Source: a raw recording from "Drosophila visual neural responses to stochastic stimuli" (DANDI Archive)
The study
The authors alter ion channel expression in single cell types of the fly motion-detection circuit and ask how the timing of their signals affects the speed tuning of motion detection. T4 (light edges) and T5 (dark edges) are direction-selective neurons.

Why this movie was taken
It is one of many recordings made to compare manipulated flies with genetic controls. By its label this female is a control: cac RNAi transgene with no target cell type. Two-photon imaging (930 nm) of the optic lobe of a living fly; T4 and T5 express GCaMP6f (brighter when calcium rises). Left: fluorescence, fixed contrast. Right: dF/F against each pixel's 25th percentile, -86.0% (black) to +518.8% (white), dim pixels damped. The session included random gratings, but what was shown during this clip, and when, is not stored. First 780 of 12762 raw frames, 4 averaged per frame, 195 frames, 0 to 59.69 s assuming 13 Hz (a header says 3 Hz, taken as an error). Smoothed by 1 px, enlarged 2x; scale not recorded. Stored frames appear already motion-corrected; 92 raw frames were moved back, so black margins and jumps may be artefacts. Stripes or uniform flicker are probably stray stimulus light. Not chosen for its content; it may be uneventful.

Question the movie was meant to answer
Do calcium signals in T4 and T5 neurons of this control fly change during the session, and if so where and when?

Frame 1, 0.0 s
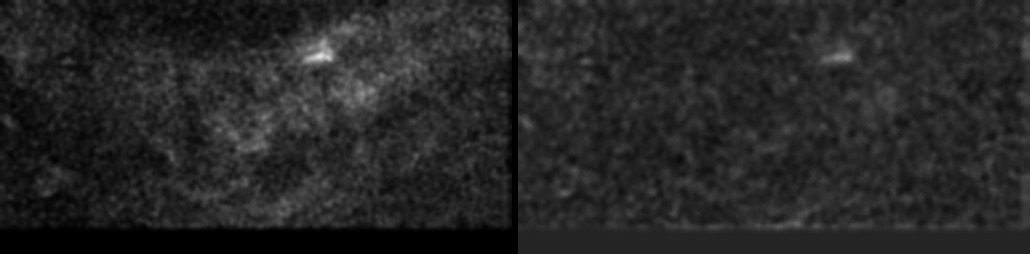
T4 and T5 neurons compute the direction in which light and dark edges move across the fly's eye. From other work, T4 dendrites in the medulla and T5 dendrites in the lobula compare differently timed inputs from neighbouring points in visual space, and both cell types send axons to the lobula plate, where four layers each prefer one of four directions. Depolarisation opens voltage-gated calcium channels, so GCaMP6f brightens when a cell's preferred motion crosses its small patch of the visual field. The study changes channel expression in chosen cell types, including knockdown of cac, the pore-forming subunit of a presynaptic calcium channel, to ask whether signal timing sets speed tuning. Here the RNAi has no target cell type, so the circuit should be close to normal.

At this moment most of the population is near its low-calcium state: the neuropil, probably lobula plate, forms a faint, patchy oblique band with little dF/F above noise. One small, branched process at the band's edge is the exception, bright in both fluorescence and dF/F, so its calcium is above its own usual low level. It is probably one axon terminal or a few neighbours, active either spontaneously or in response to a local stimulus; one frame cannot tell which.

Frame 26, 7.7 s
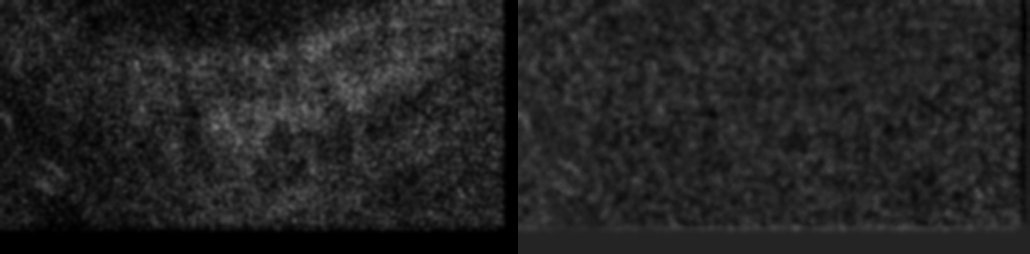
T4 and T5 calcium rises in brief, local bursts here, then the population falls back to its low-calcium state. The small process that was active at the start loses about half its dF/F within 1.5 s. By then at least two other patches further along the band have brightened, and they have largely faded by 2.5 s. A weaker rise toward the band's other end at 2.2 to 2.5 s is close to the noise. Between 3.1 and 3.7 s terminals at or beside the stronger of those patches brighten a second time, to about 110% dF/F, and then fade over the next second. By 7.7 s dF/F is nearly featureless, while the neuropil keeps its faint resting fluorescence.

The fading supports a real calcium transient in that first process over a permanently bright structure. The patches rise in no consistent order along the band, so they probably mark separate small groups of terminals, driven by weak local motion or active spontaneously. Calcium channels would then close and pumps and exchangers clear the calcium. The oblique ripples at 3.7 s probably come from tissue movement, so the second rise may be partly exaggerated, but it is already clear at 3.4 s without them.

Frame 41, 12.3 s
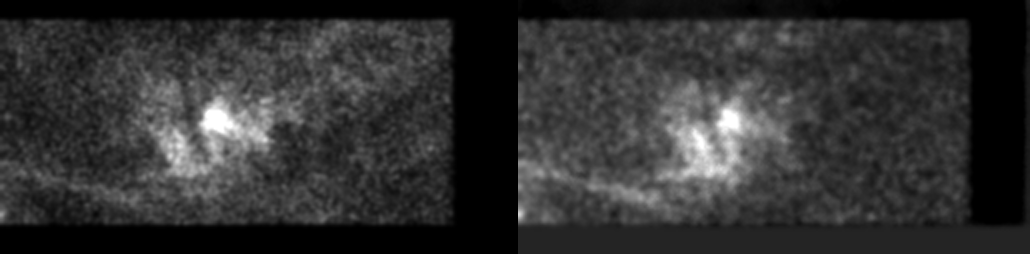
T4 and T5 terminals leave their quiet state as a calcium wave enters the neuropil and travels along the band. At 11.4 s terminals at the very edge of view, the near end of the band, light up. At 11.7 s a compact group further in is brightest, at 12.0 s an elongated group beyond it, and at 12.3 s a two-lobed group in mid-band, where a dim resting patch already lay. Each group has lost most of its dF/F within about 0.6 s of its peak.

Four steps in order fit an edge moving across the retinotopic map, opening calcium channels in one column after another. Motion correction jumps between 11.4 and 11.7 s, but the margins stay nearly level from 11.7 to 12.3 s while the activity travels on, so one structure sliding sideways is unlikely. Other flies in this dataset, including controls, show activity at this same moment of their recordings, often as a wave, so a shared visual stimulus is much more likely than spontaneous firing.

From 8.6 s, before the wave, thin curved processes along the neuropil's border brighten to about 150% dF/F; one has faded by 10.8 s while another persists. They appear while the frame is steady, which favours a calcium rise, perhaps in axons serving other terminals. The fine oblique lines at 9.8 s are probably movement.

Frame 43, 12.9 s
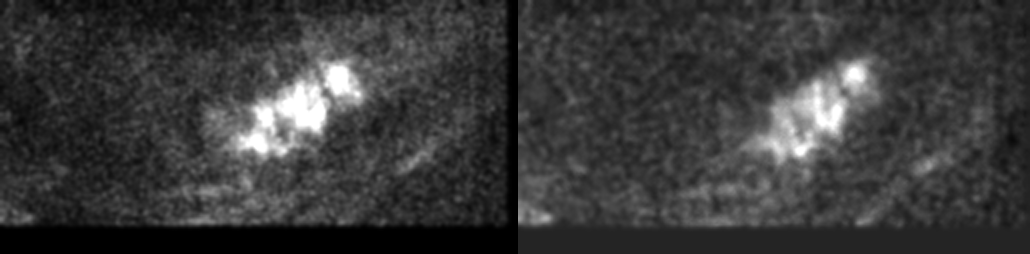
T4 and T5 terminals are now being driven in sequence along the band, each group rising as its neighbour declines. By 12.6 s the patch that was brightest at 12.3 s has dimmed but seems to lie in the same place, while an adjoining string of terminals has lit up strongly. By 12.9 s a further compact group has risen at the leading end, the middle of the string stays bright, and the trailing groups have lost dF/F.

Fine processes along the border hold nearly the same position from 12.6 to 12.9 s although the margins shift, so this advance is probably not one bright structure sliding. Registration from 12.3 to 12.6 s is less certain, because the border fibres look different.

The ordered advance strengthens the reading that a moving edge is crossing the retinotopic map, probably opening calcium channels at successive terminals, with clearance behind. Spontaneous activity is unlikely, since it would not be expected to march at the same moment in other flies.

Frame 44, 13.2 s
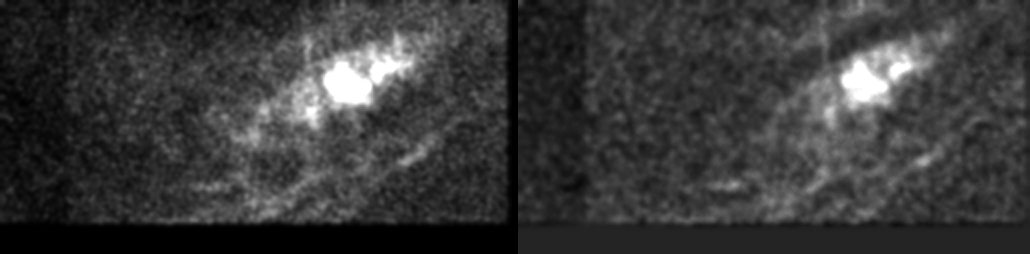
The T4 and T5 activity keeps travelling along the band in the same direction. The group that was at the leading edge at 12.9 s has grown until its dF/F reaches the top of the display range, as the mid-band string did at 12.6 s, and a further group has lit up just ahead of it. The string behind has lost most of its dF/F within about 0.3 s, leaving a faint trace.

Each group thus seems to rise, peak and fall as the next takes over, as expected if an edge drives neighbouring columns of the retinotopic map in turn. Calcium entry probably peaks where the edge now lies, while extrusion and buffering clear it behind. The decline is quick but plausible for GCaMP6f, whose signal falls within a few tenths of a second.

The partly dark margin shows that some averaged raw frames were shifted, yet the border fibre's bright spot barely moves, which argues against sliding. A focus change could still exaggerate the rise and fall.

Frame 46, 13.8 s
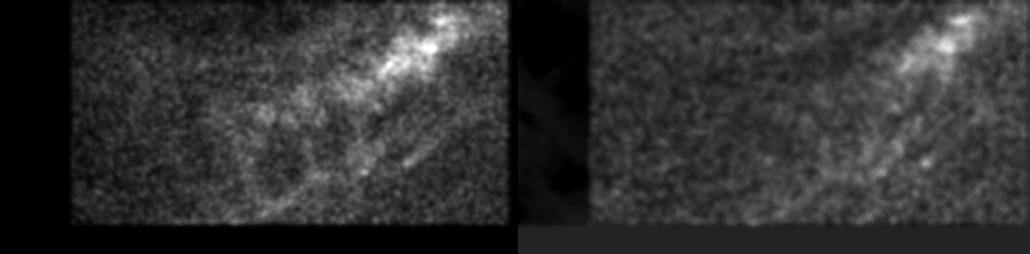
The T4 and T5 calcium wave reaches the far end of the visible band and weakens there. The group that peaked at 13.2 s loses most of its dF/F by 13.5 s, when the group just ahead becomes the strongest. By 13.8 s activity lies mainly in a string of terminals still further along, with much lower dF/F than the earlier peak.

Behind the wave, the terminals still show faint fluorescence but almost no dF/F. They have therefore probably returned to resting calcium, with channels closed and calcium extruded, and have not dropped out of focus. The border fibre's bright spot again holds its place, so sliding remains unlikely.

The weaker response at the far end may mean that the stimulus is leaving the visual area served by these terminals, or drives them less well. Fewer responsive terminals in the focal plane could look the same. Some fluorescence there is also baseline, since dF/F is less striking than raw brightness.

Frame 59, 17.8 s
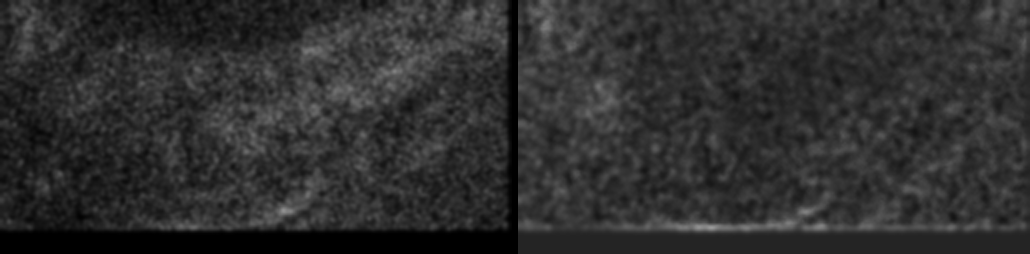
The T4 and T5 population returns to its low-calcium state once the wave has passed, and no second wave follows. The last active terminals at the far end lose nearly all their dF/F between 13.8 and 14.5 s while their resting fluorescence stays visible with the margins unchanged. The loss is therefore probably calcium clearance by pumps and exchangers after the channels close, with the cells still in view. A weak rise near mid-band and the border fibres at 14.5 s is gone by 15.1 s, barely above noise.

From 16.0 s the frame shift changes and the border fibres look different, so the focal plane may have moved slightly, yet the band persists with almost no dF/F. These cells were probably without effective drive for about 3 s, as if the stimulus had left their receptive fields or stopped. At 17.8 s a faint patch beyond the band's near end and a curved border process stand out, but the process lies beside the edge artefact, so neither is secure evidence of renewed activity.

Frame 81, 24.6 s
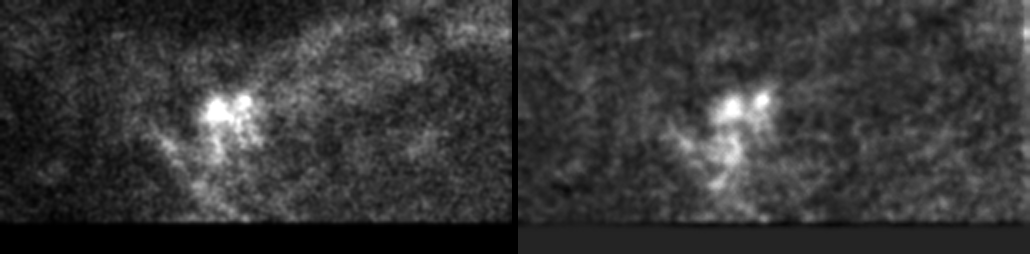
T4 and T5 terminals stay near resting calcium for several more seconds, then a second calcium wave enters from the near end of the band, where the first began. It probably starts at the edge of view by 23.4 s, lies in a faint patch just inside at 23.7 s and a little further in at 24.0 s. At 24.3 s it has reached a branched group whose bright strand runs down to the border. By 24.6 s a two-lobed mid-band group is bright in fluorescence and dF/F, with weaker processes still leading to the border, possibly the axons that feed these terminals. The terminals further along stay quiet. The ordered approach fits another edge crossing the retinotopic map in the same direction.

Before that, a small patch beyond the band's near end and two border fibres brighten modestly at 18.2 to 19.1 s, then dim. The margins hardly shift during this rise, so a small calcium response is possible, and the curved process I doubted at 17.8 s extends clear of the edge, so it is a real fibre. The fibre changes from 21.2 to 23.1 s accompany a large frame shift and are less trustworthy.

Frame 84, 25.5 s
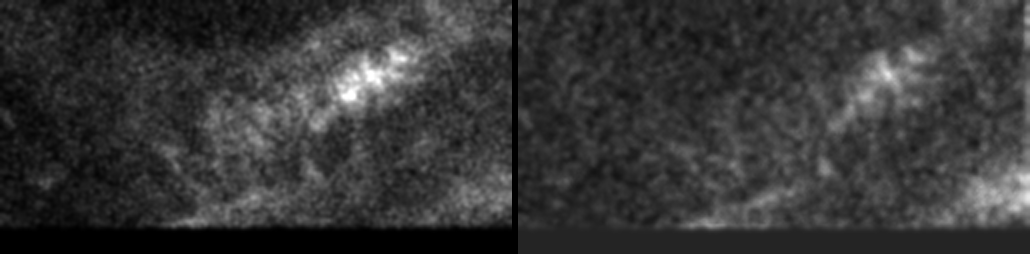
The second calcium wave passes mid-band and continues through the T4 and T5 terminals in the first wave's direction. The two-lobed group fades by 24.9 s as neighbours further along the band light up, led by one compact terminal. That terminal weakens by 25.2 s, and by 25.5 s a string of terminals further on is active while those behind are near baseline. The advance is about as fast as the first wave's and follows the same strip of neuropil, as expected if another edge, moving the same way at a similar speed, drove neighbouring columns in turn.

A thin process beneath the compact terminal brightens at 24.9 s, stays in place at 25.2 s and dims to a spot by 25.5 s. It is probably a neurite carrying a calcium transient of its own, and with the margins nearly steady it argues against sliding. The last string's dF/F is modest, so its raw brightness is partly baseline. Tissue across the border also brightens, but it lies at the image edge, where shifting tissue could look the same.

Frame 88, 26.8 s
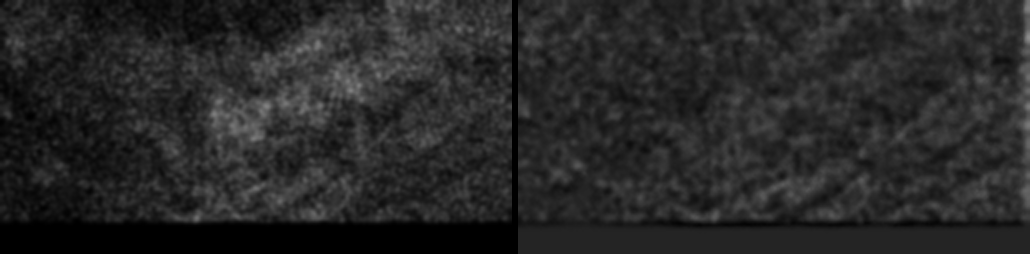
The second wave ends here, and the T4 and T5 terminals return to resting calcium. At 25.8 s the terminals that were strong at 25.5 s have weakened, and activity reaches a little further, to the far edge of view. By 26.2 s it is near the noise, and no further group takes over by 26.8 s. The wave therefore seems to have run the whole visible band. The band keeps its faint resting fluorescence, so the loss is probably calcium clearance after the drive passed, as after the first wave.

The tissue across the border fades over the same 0.7 s. That could be a shared calcium decline or movement at the image edge. Border fibres also dim, but the oblique ripples at 26.8 s suggest movement.

The two waves began about 12 s apart and ran in the same direction along the same strip. That would fit two passes of an edge, perhaps one light and one dark, which T4 and T5 would report separately within shared layers, but the signal cannot tell the two cell types apart.

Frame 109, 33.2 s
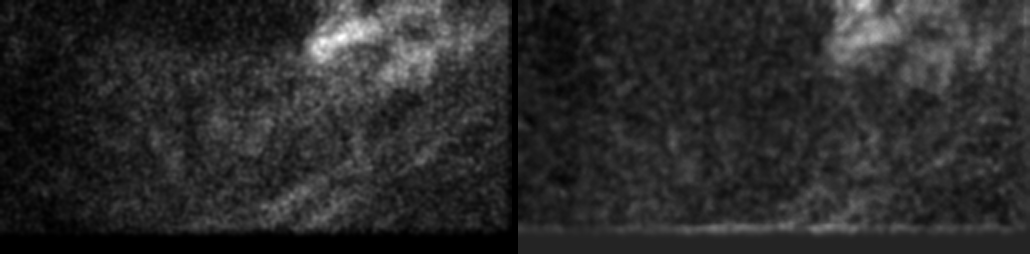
T4 and T5 terminals stay near resting calcium for about 6 s, apart from one border process that brightens faintly at about 28.0 s, then a new burst begins. Through the pause the band keeps faint resting fluorescence with almost no dF/F, so the cells are still in view and probably lack effective drive.

The burst is just detectable at the far end of the band at 32.9 s. By 33.2 s an elongated group on the neuropil's border opposite the fibres and a second, weaker group beside it are bright in both fluorescence and dF/F, while the rest of the band stays quiet. The first two waves left this border nearly silent, so a different set of terminals is now responding, probably in another lobula plate layer, which would mean another preferred direction. The burst also starts at the far end, where the earlier waves finished.

The frame shift changes and mid-band detail looks different, so tissue moving into view may contribute, as it may for the border fibres' weak return. It comes about 9 to 10 s after the second wave began.

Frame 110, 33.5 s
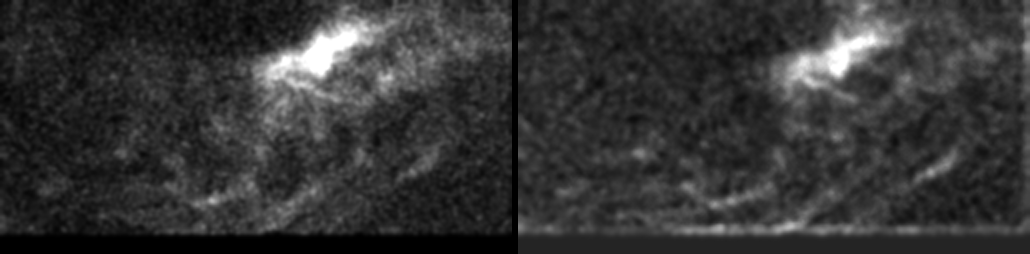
The T4 and T5 burst grows into a much stronger response within about 0.3 s and spreads along the border strip toward the near end, against the direction of the first two waves. The elongated group is now compact and intensely bright, with dF/F near the top of the display range. Neighbouring terminals on its near-end side light up as well, and a thin process emerges beneath them, probably a neurite sharing the transient. The second, weaker group has lost much of its dF/F.

This growth on one side and decline on the other would fit an edge now moving the opposite way across the retinotopic map. From other work, neighbouring lobula plate layers prefer opposite directions: front-to-back beside back-to-front, and upward beside downward (PMC5582866). Terminals in one layer falling silent while those beside them respond is what that arrangement predicts, although one step cannot establish a wave.

One border fibre keeps nearly the same place, so simple sliding is unlikely to explain the spread. Border fibres and terminals both look sharper, however, so a small focus shift or less motion blur may exaggerate the rise.

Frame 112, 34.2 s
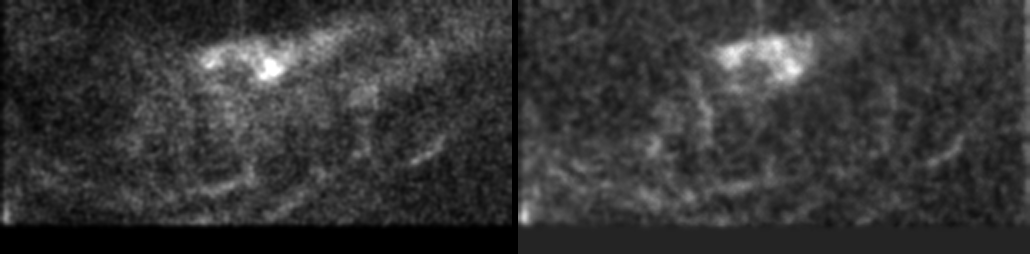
A third calcium wave is now crossing the T4 and T5 terminals, and it runs the opposite way to the first two, from the far end toward the near end. By 33.8 s a compact group just ahead has taken over as the strongest response, near the top of the dF/F range, while the group behind it has declined. By 34.2 s the response is weaker and has moved on again, into an arched set of terminals nearer the starting end of the earlier waves. The terminals behind have almost no dF/F, so they are probably clearing calcium.

The wave stays in the strip along the border opposite the fibres, while the mid-band strip that carried the first two waves remains close to baseline. An edge moving in the reverse direction, exciting only terminals tuned to it, explains both the reversal and the change of strip. The two strips are therefore probably separate lobula plate layers with opposite preferred directions.

The front advances about as fast as the earlier waves, and the two clearest border fibres drift too little to account for it. The drop in strength could mean weaker drive or fewer responsive terminals in focus. Thin processes below the active group rise barely above noise.

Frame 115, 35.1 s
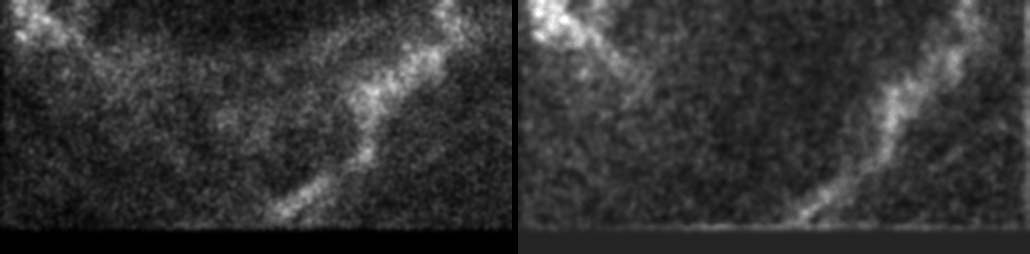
T4 and T5 activity moves on from the arched group as the third wave continues toward the near end, while a second region switches on behind it. By 34.5 s the arched terminals lose much of their dF/F while a broader, weaker set beside them rises. By 34.8 s activity has moved further that way, and by 35.1 s it is strong at the edge of view, with resting levels behind. An edge crossing successive columns would produce this order.

On the other side of the neuropil, a patch in the far half of the band and the stalk beneath it brighten in place at 34.5 s, already continuous with a fibre that reaches in from the border. By 35.1 s the bright strand runs on into the band toward its far end. A fibre leading through a stalk into a row of terminals looks like an axon bundle and the terminals it feeds, with calcium raised along its length.

The image margins barely move, and the resting band keeps its usual pattern, so a large shift of focus is unlikely. The border fibres do fade, however, so a small one cannot be excluded. These terminals are probably answering a different feature of the stimulus, or motion in a different direction, from those in the passing wave.

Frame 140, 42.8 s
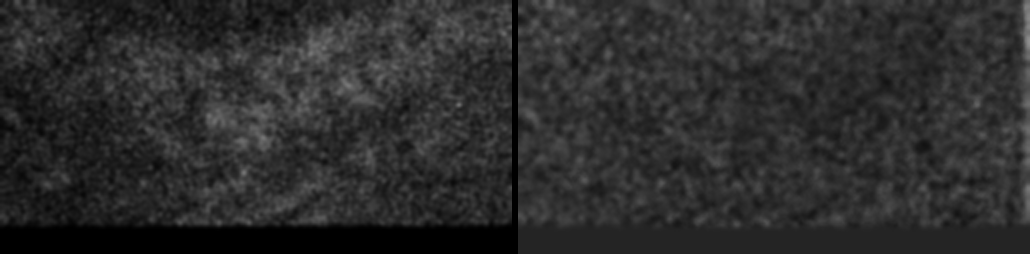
The third wave ends and the T4 and T5 terminals return to resting calcium, while the strand on the other side of the neuropil stays active longer. The wave's last group is still bright at the edge of view at 35.4 s and gone by 35.7 s, so the edge has probably left the receptive fields in view.

The strand and its stalk remain bright through 37.5 s, about 3 s in all, whereas terminals in the waves faded within a few tenths of a second. The strongest part shifts gradually toward the band's far end, which peaks at 37.5 s at about 300% dF/F. Once the decline starts, that end loses half its dF/F in roughly 0.6 s, nearly as quickly as the wave terminals. Prolonged drive therefore explains the long response better than slow clearance, with pumps and exchangers restoring calcium when the drive stops. The strand holds its position and the resting band its pattern, so tissue drift is unlikely to have made it.

A small process at the far end flashes again at 40.6 to 41.2 s, to about 180% dF/F, and fades, probably a local response of a few terminals. By 42.8 s the band keeps its resting fluorescence with almost no dF/F, so the cells are probably undriven.

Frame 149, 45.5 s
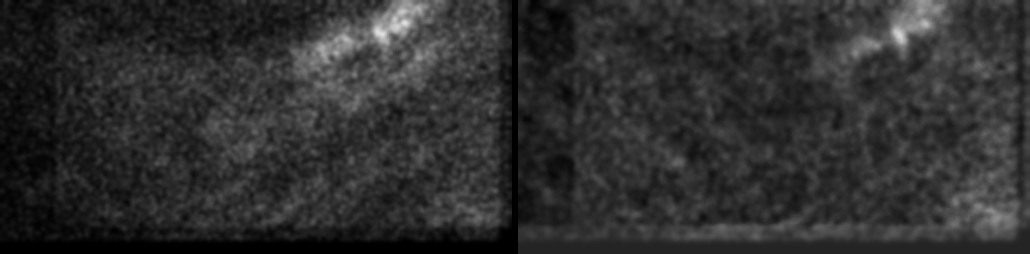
T4 and T5 terminals stay near resting calcium for about 2 s more, then a local burst begins at the far end of the band at about 45.2 s. Until then the band keeps its faint resting fluorescence with dF/F no higher than noise, so the cells are in view but probably lack effective drive. At 45.2 s a small group lights up at the edge of view, and by 45.5 s a string of terminals along the border opposite the fibres is bright in both fluorescence and dF/F, while mid-band terminals stay quiet. This is the strip that carried the third wave, so calcium channels have probably opened in the same layer again, at the end where that wave started.

A faint strand already ran along that border at 44.6 s, which favours a calcium rise in terminals already in view. The frame shift changes with the burst, however, so tissue moving into focus may add to it, and the weaker patch across the neuropil, at the image edge, is not secure. Onset comes about 12 s after the third burst began, as the second wave followed the first by about 12 s.

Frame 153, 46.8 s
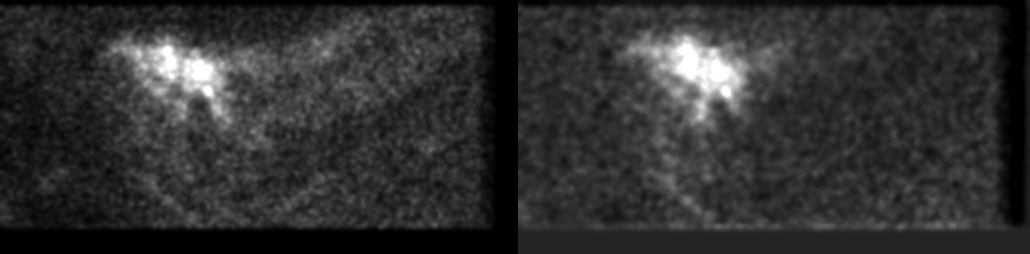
A fourth calcium wave crosses the T4 and T5 terminals, and like the third it runs from the far end toward the near end along the border opposite the fibres. The compact group near the edge of view fades first, and by 45.8 s its neighbours further along the same border are strongest. A small terminal group lights up ahead of them at 46.2 s, and by 46.8 s a larger, branched group beyond it reaches the top of the dF/F range. The border strip behind keeps faint fluorescence but little dF/F, probably because its calcium is being cleared while it stays in view.

The mid-band strip that carried the first two waves stays near baseline. Each strip has now carried two waves, both in the same direction and opposite to the other strip's. This strengthens the reading of two layers with opposite preferred directions, each driven when an edge moves its way. Two passes per direction might be one light and one dark edge, seen by T4 and T5 in turn, but that is a guess.

The advance far exceeds the margin shift, so sliding cannot explain it. Tissue movement blurs 46.5 s, so sharper focus may exaggerate the final jump. The thin process appearing below at 46.8 s could be an active neurite or a fibre entering focus. The patch across the neuropil peaks at 45.8 s and soon fades, but at the image edge it remains insecure.

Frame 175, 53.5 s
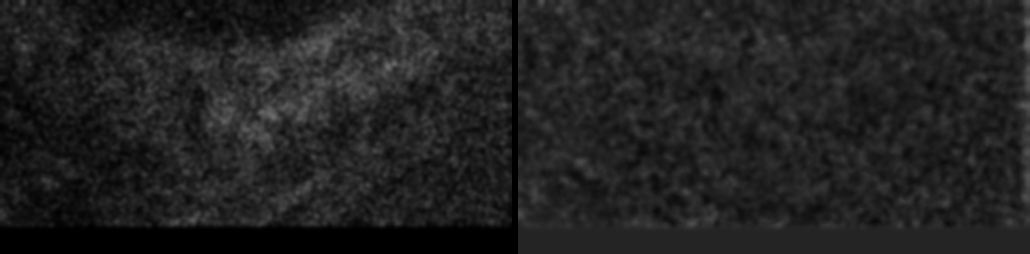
The fourth wave runs on to the near end and leaves view, and the T4 and T5 terminals return to resting calcium. At 47.1 s the activity has moved to the near-end side of the branched group, at 47.4 s only a weak trace remains near the edge of view, and by 47.7 s dF/F is back to noise. The edge has probably passed out of these receptive fields, letting calcium channels close and pumps clear the calcium. The band's resting fluorescence persists. The thin process beneath the group stays bright at 47.1 s and fades with it, which favours a neurite sharing the transient over a fibre drifting out of focus.

From 48.9 to 50.2 s a mid-band patch and its stalk toward the lower border brighten modestly, the patch reaching about 125% dF/F at 49.8 s, then fade by 51.4 s. The frame is nearly steady then, so a small response in a few terminals and their axon is likely, though tissue drift could add to it. The terminals then remain quiet to 53.5 s, probably undriven.

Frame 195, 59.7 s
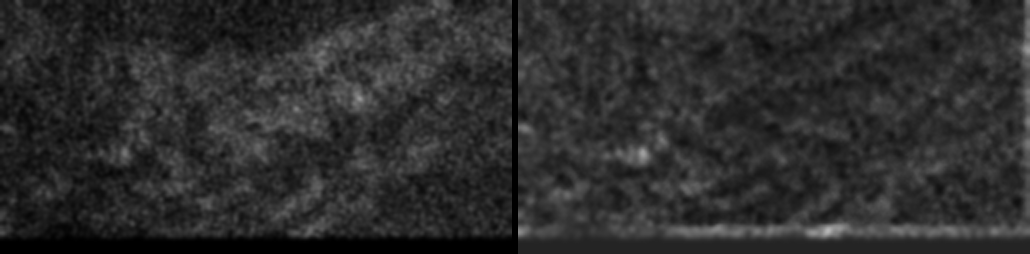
T4 and T5 terminals stay near resting calcium until about 57.2 s, when several processes along the neuropil's lower border begin to brighten together. They are clear at 57.5 s, reach about 100 to 125% dF/F at 57.8 to 58.8 s and have largely faded by 59.7 s. The pattern closely resembles the one these fibres showed at about 9 to 10 s and again at about 33.5 s, roughly 24 s apart each time. They begin to brighten before the margins shift much, and other flies in the dataset become active at the same time. A calcium rise in axons, driven by a repeated part of the stimulus, is therefore likely, although the changing margins and the oblique ripples at the end show that movement also alters them.

A small group below the band's near end brightens with the fibres from about 57.8 s, and is still compact and clear at 59.7 s, far weaker than the wave peaks. It lies at the tip of a border process and also appeared with the fibres at about 10 s, so it probably belongs to the same response. The rest of the band keeps its resting fluorescence with little dF/F. No neighbour takes over before the clip ends, so a fifth wave cannot be claimed; the bright line along the margin is an edge artefact.

